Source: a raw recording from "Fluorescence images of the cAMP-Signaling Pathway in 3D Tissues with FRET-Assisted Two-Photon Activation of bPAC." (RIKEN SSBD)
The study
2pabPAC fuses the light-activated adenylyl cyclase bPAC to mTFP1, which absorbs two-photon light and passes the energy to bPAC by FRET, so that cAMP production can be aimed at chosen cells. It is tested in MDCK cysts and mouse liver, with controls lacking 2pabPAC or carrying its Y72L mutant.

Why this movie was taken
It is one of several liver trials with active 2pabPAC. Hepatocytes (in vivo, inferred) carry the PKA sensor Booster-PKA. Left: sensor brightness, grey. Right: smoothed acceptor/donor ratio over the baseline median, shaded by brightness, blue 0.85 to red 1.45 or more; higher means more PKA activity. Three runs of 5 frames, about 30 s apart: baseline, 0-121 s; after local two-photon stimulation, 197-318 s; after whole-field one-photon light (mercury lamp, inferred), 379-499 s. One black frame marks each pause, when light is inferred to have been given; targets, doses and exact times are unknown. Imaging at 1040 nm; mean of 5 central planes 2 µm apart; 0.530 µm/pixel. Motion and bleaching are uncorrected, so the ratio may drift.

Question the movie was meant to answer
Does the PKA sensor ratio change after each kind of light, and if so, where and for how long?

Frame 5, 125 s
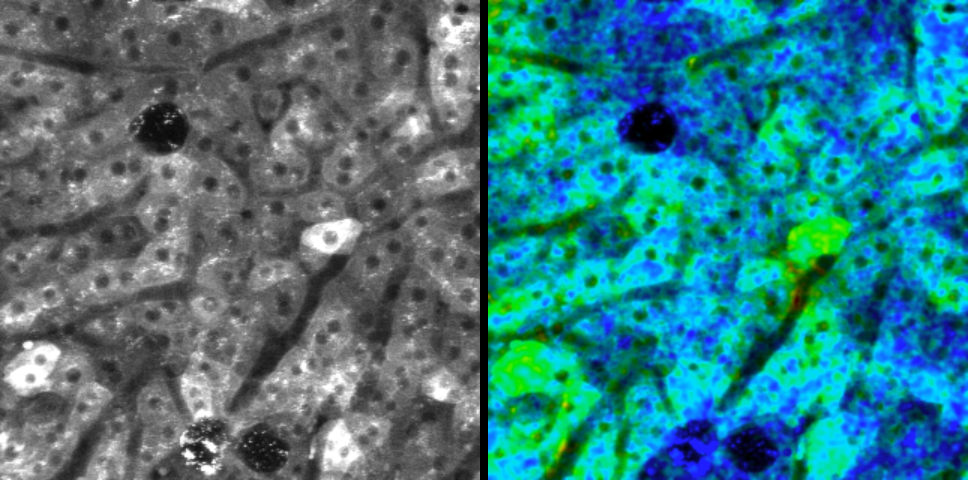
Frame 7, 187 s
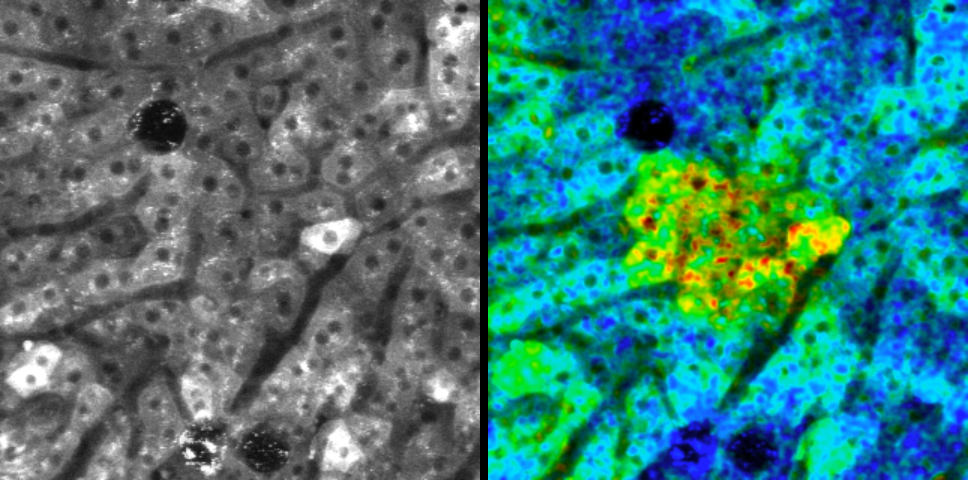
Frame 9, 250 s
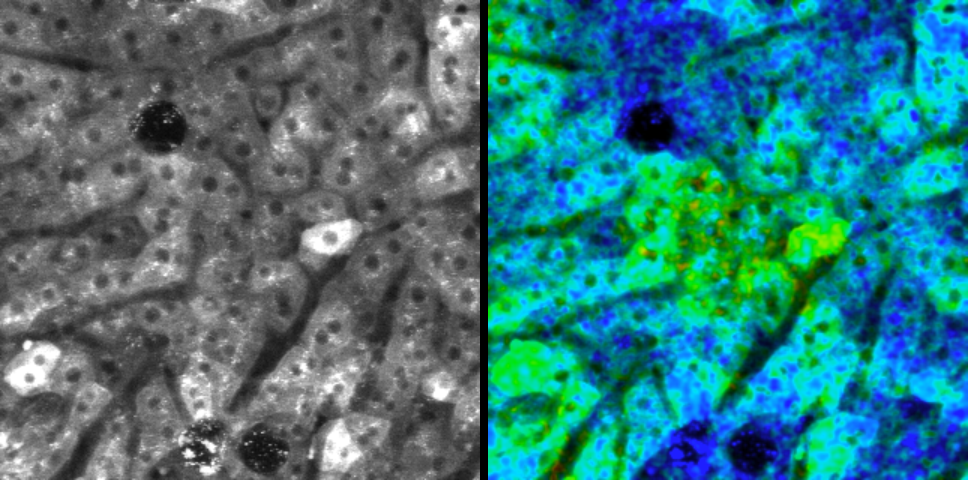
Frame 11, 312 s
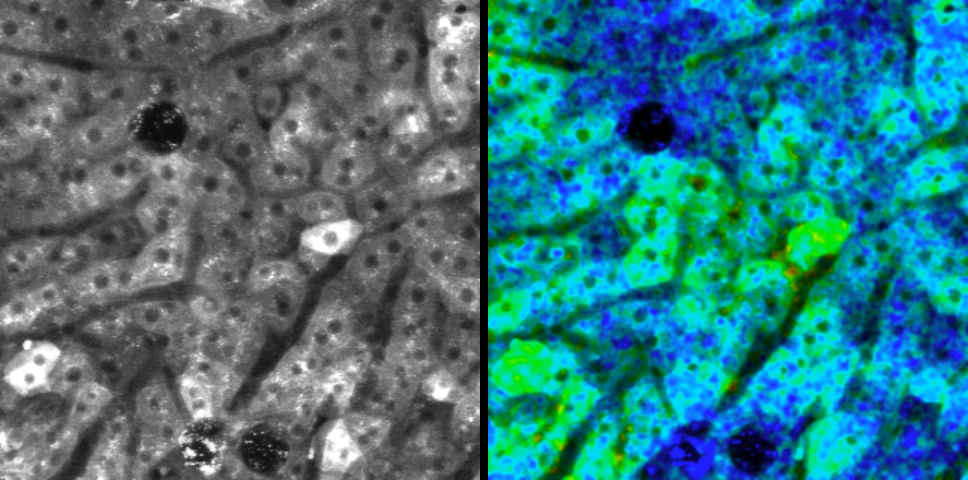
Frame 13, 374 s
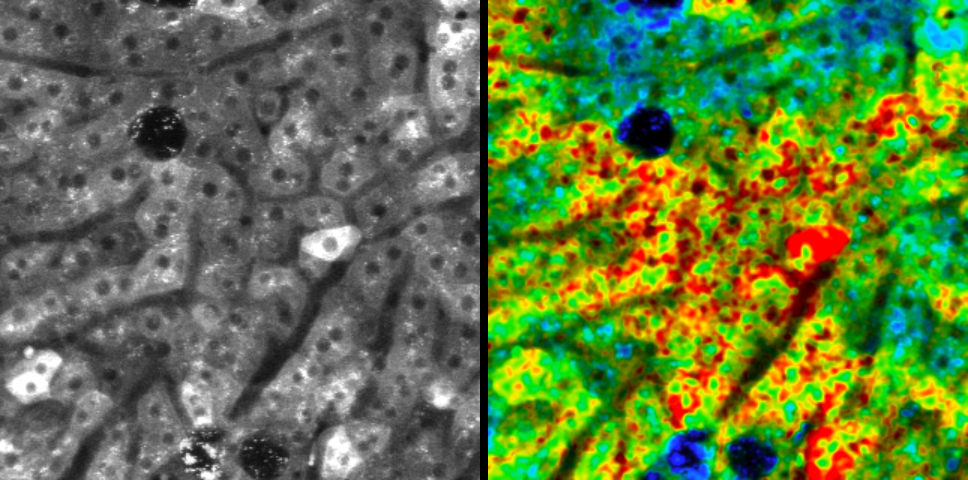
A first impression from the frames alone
Cell-sharp step in PKA activity lasts about two minutes between adjoining hepatocytes of one plate. Seen: at 187 s the ratio drops steeply between an activated hepatocyte and its immediate plate neighbour. The edge stays at the same place as the group fades, and a faint remnant of the column still has a crisp border at 281-312 s. No neighbouring ring rises. The opposite side, toward the tip cell, is graded. Established: hepatocytes are gap-junction coupled and cAMP can pass, and whole-field light later shows that these neighbours can respond. Inference: phosphodiesterases confine cAMP, leaked cAMP stays below PKA's threshold, or coupling differs across cell borders, being weak at the sharp edge and stronger on the graded side. Uneven light alone could also make the two kinds of edge.

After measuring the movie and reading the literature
Light-triggered PKA activity stops at some liver cell borders
After a local light stimulus, PKA activity rose in some mouse liver cells but not detectably in two next-door cells of the same rows over about two minutes, most simply because the light reached one cell and not the other and too little signal crossed to be seen.

Tests that would decide the mechanism cannot be run here: the light mask, a cAMP sensor, phosphodiesterase inhibition and connexin block are absent. What follows is mainly about what is seen.

Hepatocytes are coupled by gap junctions, which can pass cAMP. On the left of the patch, sharing is not visible. Two plate cells read +0.21 and +0.20 while their next-door neighbours read 0.00 and -0.02, with ROI noise 0.016. The change takes 6-8 um, against about 3 um for an ideal step, and follows cell outlines. The edge stays put while the inner cells fade, and is near noise by 312 s. The two neighbours later respond to whole-field light (0.34 and 0.29).

This is 2 of 2 pairs at that edge, but only 2 of 12 sectors of the patch are sharp. The statement that no ring rises is wrong elsewhere: five rim ROIs, including the bright tip cell, rise by 0.07-0.14 and then fall without delay, and a cell below the patch may rise by 0.03.

Sharp sectors recur in 4 of 4 other active movies, 36 of 83 sectors in all; one sector of 83 shows a later rise above 0.03. In the movie with three local rounds, 5 of 5 sectors sharp in round 1 stayed low in round 2 and rose to 0.15-0.20 in round 3. Those edges depend on the stimulus, not on permanent barriers. The main movie has one round, so its own border was not tested this way.

A lit disc averaged within each cell fits the main patch (R2 0.91) better than exponential spread (0.71), but it is fitted, misses the tip cell, and a smooth radial curve does as well (0.92). The round named '3 cells' produced a patch larger than three cells, so stray light or early unseen spread happened somewhere. The Y72L control shows only a weak bump, though not pure silence.

Processing: smoothing and averaging five planes can soften an edge and could make the graded sides; they are unlikely to create a sharp step. Colour clipping is 0.2% or less in these frames. A slow drift of -0.03 in the outer cells could hide a small rise.

I commit to light or dose placing the edge (about 65%), with little transfer visible to this sensor. The nearest paper opened shows cAMP crossing gap junctions in ovary. What remains is a small, unexplained lack of visible sharing at two hepatocyte borders; the source paper could not be read.

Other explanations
1. Phosphodiesterases or a PKA threshold hide leaked cAMP (about 45% as a contributor; compatible with light). For: responsive neighbours stay flat (2 of 2). Against: untested; no cAMP readout.
2. Border-specific coupling, weak left and strong right (about 10%). For: rim cells rise only on some sides. Against: they do not lag; partial light or depth overlap gives the same; 5 of 5 sharp sectors in another movie were crossed in a later round, although that does not test this border.
3. Gap-junction spread during the unimaged pause built the patch (about 25%). For: patch exceeds 3 cells in the '3 cells' round; smooth radial curves fit almost as well as a disc. Against: no outward wave afterwards; poor exponential fit. A nonlinear sensor could flatten a gradient.
4. Unequal 2pabPAC or sensor (under 5%): both sides respond to whole-field light.
5. Drift, bleaching or colour scale as the source of the step (under 3%): baseline median 0.979-0.982, red clipping 0.2% or less in frames 7-11.
6. Depth averaging (5 planes, 8 um span) as the source of graded edges: possible, untested; slanted borders would be blurred.

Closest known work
All opened by passage only, none in full.
Nearest: PMC12704752, cAMP from granulosa cells diffuses through gap junctions to the mouse oocyte in about 10 min, almost completely inhibited by carbenoxolone. Same: live imaging of cAMP signalling between coupled mouse cells. Differs: spread, ovary, cAMP sensor, longer time. What is left as new: a PKA step between adjoining hepatocytes, 2 pairs, cause unknown.
PMC3887319: review; gap junctions pass cAMP, hepatocyte Cx32 spreads the glycogenolytic response with IP3 and calcium waves. No PKA border imaging in passages read.
PMC3849486: Cx26, not Cx32 or Cx43, redistributes cAMP between HeLa cells. Differs: cell line, cell-cycle times.
PMC11496778: Booster-PKA shows wide PKA activation of neighbours by PGE2; same sensor, extracellular messenger.
PMC7383902: intravital PKA FRET in mice; passages read do not treat hepatocyte borders.

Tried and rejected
Fixed barrier: rejected for 5 of 5 sharp sectors of the 3-round movie, not tested for the main border. Pure exponential spread: poor fit. Delayed neighbour rise: 1 of 83 sectors above 0.03. Neighbour unable to respond: rejected. Limits: fits at some graded sectors hit their bounds, two sector tests used thresholds I chose, whole-field ratios are clipped at 1.45, and outer cells drift to -0.03 relative to far tissue, which could hide a small rise.

